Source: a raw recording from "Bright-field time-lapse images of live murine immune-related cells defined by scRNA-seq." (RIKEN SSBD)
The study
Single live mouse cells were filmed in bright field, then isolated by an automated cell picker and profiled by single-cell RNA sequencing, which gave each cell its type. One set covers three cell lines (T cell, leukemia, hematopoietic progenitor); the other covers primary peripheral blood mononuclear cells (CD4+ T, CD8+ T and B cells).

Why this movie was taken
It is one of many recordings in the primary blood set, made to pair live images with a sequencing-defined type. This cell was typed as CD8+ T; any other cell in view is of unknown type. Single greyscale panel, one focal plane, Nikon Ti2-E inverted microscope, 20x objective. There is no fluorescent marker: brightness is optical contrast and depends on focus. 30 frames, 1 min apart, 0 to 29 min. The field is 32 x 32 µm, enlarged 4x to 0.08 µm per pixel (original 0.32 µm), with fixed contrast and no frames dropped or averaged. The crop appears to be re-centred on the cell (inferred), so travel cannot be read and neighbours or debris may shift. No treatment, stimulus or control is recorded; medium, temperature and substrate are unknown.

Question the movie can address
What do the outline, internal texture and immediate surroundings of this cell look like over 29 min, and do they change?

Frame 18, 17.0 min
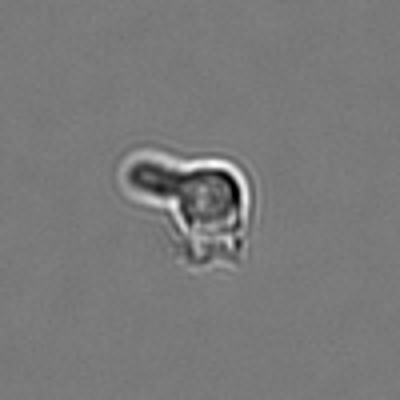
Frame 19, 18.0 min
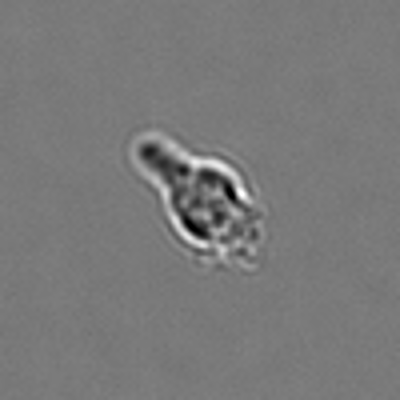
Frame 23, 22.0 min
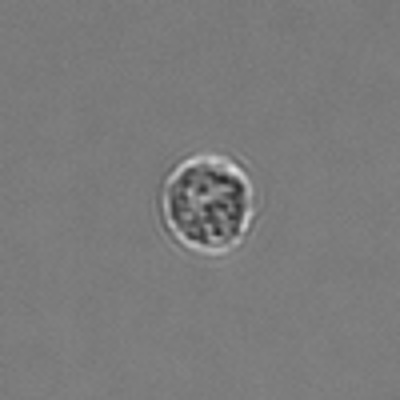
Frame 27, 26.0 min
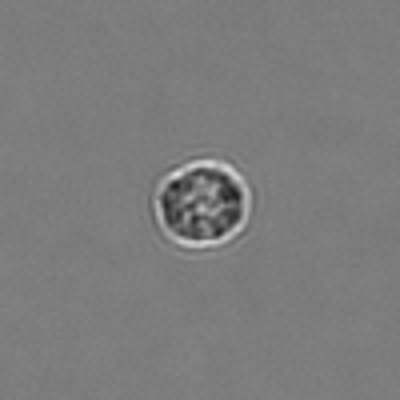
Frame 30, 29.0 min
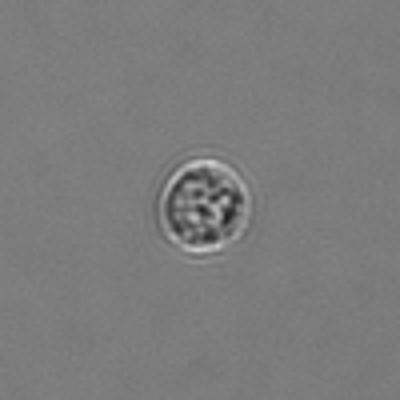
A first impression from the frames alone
Both poles are lost within about two minutes, after the longest-lived front, and polarity does not return. Frames: earlier front withdrawals (6, 10, 13 min) all kept the rear knob. From 16 to 19 min a ruffled front is present in four consecutive frames. It breaks into small ruffles at 18 min and narrows to a stalk at 19 min, when the tail is already short, pale and no longer a dense knob. At 20 min only a dense corner remains near the former front, and from 21 to 29 min the cell is round. So the rear weakens before the front is gone, unlike earlier cycles. Inference: the rear may be the polarity memory, and losing it turns a routine withdrawal into a full reset. Detachment, fading signal, light stress or cooling could cause the same change. The abrupt, two-state look is the most striking event in the movie.

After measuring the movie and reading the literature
A crawling T cell abruptly becomes round
One mouse CD8+ T cell that had kept a front and a tail for at least 19 minutes became round within about two minutes and stayed round for the remaining 8 minutes of the film, but the cause was not tested, and in other T cells of the same dataset most such roundings reversed within 1 to 7 minutes.

The test the causal claim needs, whether losing the tail commits a cell to rounding, cannot be run on one event at one frame per minute, and the nearest available check came out against it.

A crawling T cell has a ruffling front and a dense knob at the rear, the uropod. The collapse itself is real. The cell is elongated in 20 of 20 frames to 19 min (aspect ratio 1.30-2.10), intermediate at 20 min and round in 9 of 9 frames from 21 min (1.02-1.14). It is the same cell: the background pattern lets the crop's travel be recovered, the steps across the event (8.0, 7.0, 10.0 um) are ordinary and no second cell is in view.

Some measurements favour the reader. In 3 of 3 earlier front withdrawals the knob stayed dark. At 19 min the knob is the palest of 20 frames, 3.4 SD below the earlier mean, and uniform blur does not reproduce this selectively. Others do not. The tail is no shorter, the whole cell dims in that same frame, and relative to the body the knob is only slightly paler than at 8 or 11 min (0.90 against 0.99 and 1.07). The 'longest-lived front' is not supported.

In plate2_14, also CD8+, the tail vanished in five episodes and was back a minute later in four, once after the cell was nearly round, with the tail on the same side; the fifth runs to the end of the movie. In three other T-cell movies, 8 of 8 abrupt roundings reversed within 1-6 min, or 5 of 5 within 1-7 min at a stricter limit. So rounding is common, and tail loss is not a commitment there. The same counts also work against calling this event entirely routine: this cell did not recover in 8 min. A looser roundness limit adds one CD4+ cell with no recovery in 7 min, and half of the eight comparisons come from one mostly round cell.

After rounding the crop still moves at 8.7 um/min in a steadier line, as does a permanently round cell in plate6_58. I infer passive drift with crawling stopped. Whether the cell first let go of the surface is untested; there was no speed jump.

The nearest paper opened shows naive human T cells attaching and detaching intermittently; others describe run and stop modes with vanishing uropods, receptor-driven uropod loss, uropod stability and persistence, and a refractory rear in neutrophil-like cells. The record is silent and its paper was not found. What remains is one more example of a known kind of change, with cause untested.

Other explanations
1. Rear as polarity memory, its loss causing a lasting reset (the reader's reading): about 6%. No test of cause can be run. For: knob lowest of 20 frames just before the front goes; 3 of 3 earlier front minima kept the knob; no recovery in 8 min; uniform blurring of earlier frames did not selectively fade the knob (mean ratio 1.36, 1.38, 1.33, 1.18 at blur 0, 3, 5, 7 px), so a simple focus blur does not fully explain it. Against: the ordering is 1 frame; the whole cell dimmed in the same frame; in plate2_14 the tail was lost by eye in 5 episodes (frames 4, 6, 22, 26, 28-30) and was back on the next frame in 4 of 5, including once from a nearly round shape (AR 1.10, frames 5-7) with the tail on the same side. The fifth runs to the end of the movie.
2. Detachment or lift-off first, rounding as consequence: about 20%. For: cell-wide contrast change at frame 20, drift-like motion, intermittent adhesion of naive T cells. Against: no speed jump (8.0, 7.0, 10.0 um/min). Needs interference reflection.
3. Light stress, cooling or another external cause: about 7%. The test, neighbours rounding at the same time, cannot be run: 32 um crop. plate3_62 on the same plate shows no event at that movie time, but simultaneity is unknown and it was never strongly polarised.
4. Death: about 3%. Round outline with granular texture, no blebs or swelling to 29 min; record says the cell was later sequenced. No viability dye.
5. Cell swap, splice or focus artefact: about 2%. Continuous displacement, closure 28/28, no second cell.
6. Contact or antigen-receptor stop: about 2%. No neighbour in frames 17-21; that arrest gives multiple ruffling protrusions.

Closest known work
Nearest: PMC10562802 (opened, passages). Human naive CD4 T cells alternate between adherent and non-adherent states on ICAM-1, seen by interference reflection; non-adherent cells wash away under flow. Same: T cells leaving an attached state without an imposed stop signal. Differs: human CD4, known chemokine and substrate, and unattached cells may stay polarised.
PMC9090490 (opened, passages): cytotoxic T cells in collagen, run and stop modes emerging at about 150 s; notes cases where the uropod vanishes although the rear can still be identified. Differs: 3D matrix, light-sheet, 2-5 s.
PMC2928276 (opened, passages): T-cell receptor stimulation removes the uropod and stops migration. Differs: stimulus, and multiple protrusions rather than a smooth sphere.
PMC2808253 (opened, passages): nocodazole makes uropods transient with frequent turning. Differs: drug, cell line.
PMC8595366 (opened, passages): the rear of polarised neutrophil-like HL60 cells resists new inputs through myosin II. Same: the general idea of a rear that stores polarity. Differs: optogenetic input, channels, cell type, no rounding.
Left as new: only one more example, in an unlabelled mouse blood CD8+ T cell at 1 min sampling.

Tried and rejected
Cell swap: tested by background registration, rejected. Uniform focus blur as the sole cause of the pale knob: not supported, though a tail at a different height was not testable. Using plate3_62 as a drift reference gave own speed 8.8 um/min before and 3.8 after, but the later steps of the two cells do not correlate (0.08, -0.15) and a common field is unknown; not relied on. One script returned no output and was rerun in two parts. Limits: plate8_29 from frame 18-19 is affected by an overlapping second cell, so 1-2 of its 4 events are less certain; tail loss in plate2_14 is by eye; front and rear areas use a rough opening-based body mask; knob positions were seeded by hand; recovery counts depend on thresholds (given above).
Processing: the 4x bicubic enlargement and fixed contrast cannot create or remove a 4-5 um tail and front; no averaging or dropped frames are recorded. Re-centring hides travel but not shape. Ending at 29 min is an excerpting limit and makes 'does not return' only 'not within 8 min'. One focal plane and 1 min sampling could produce or hide the apparent order of tail and front.

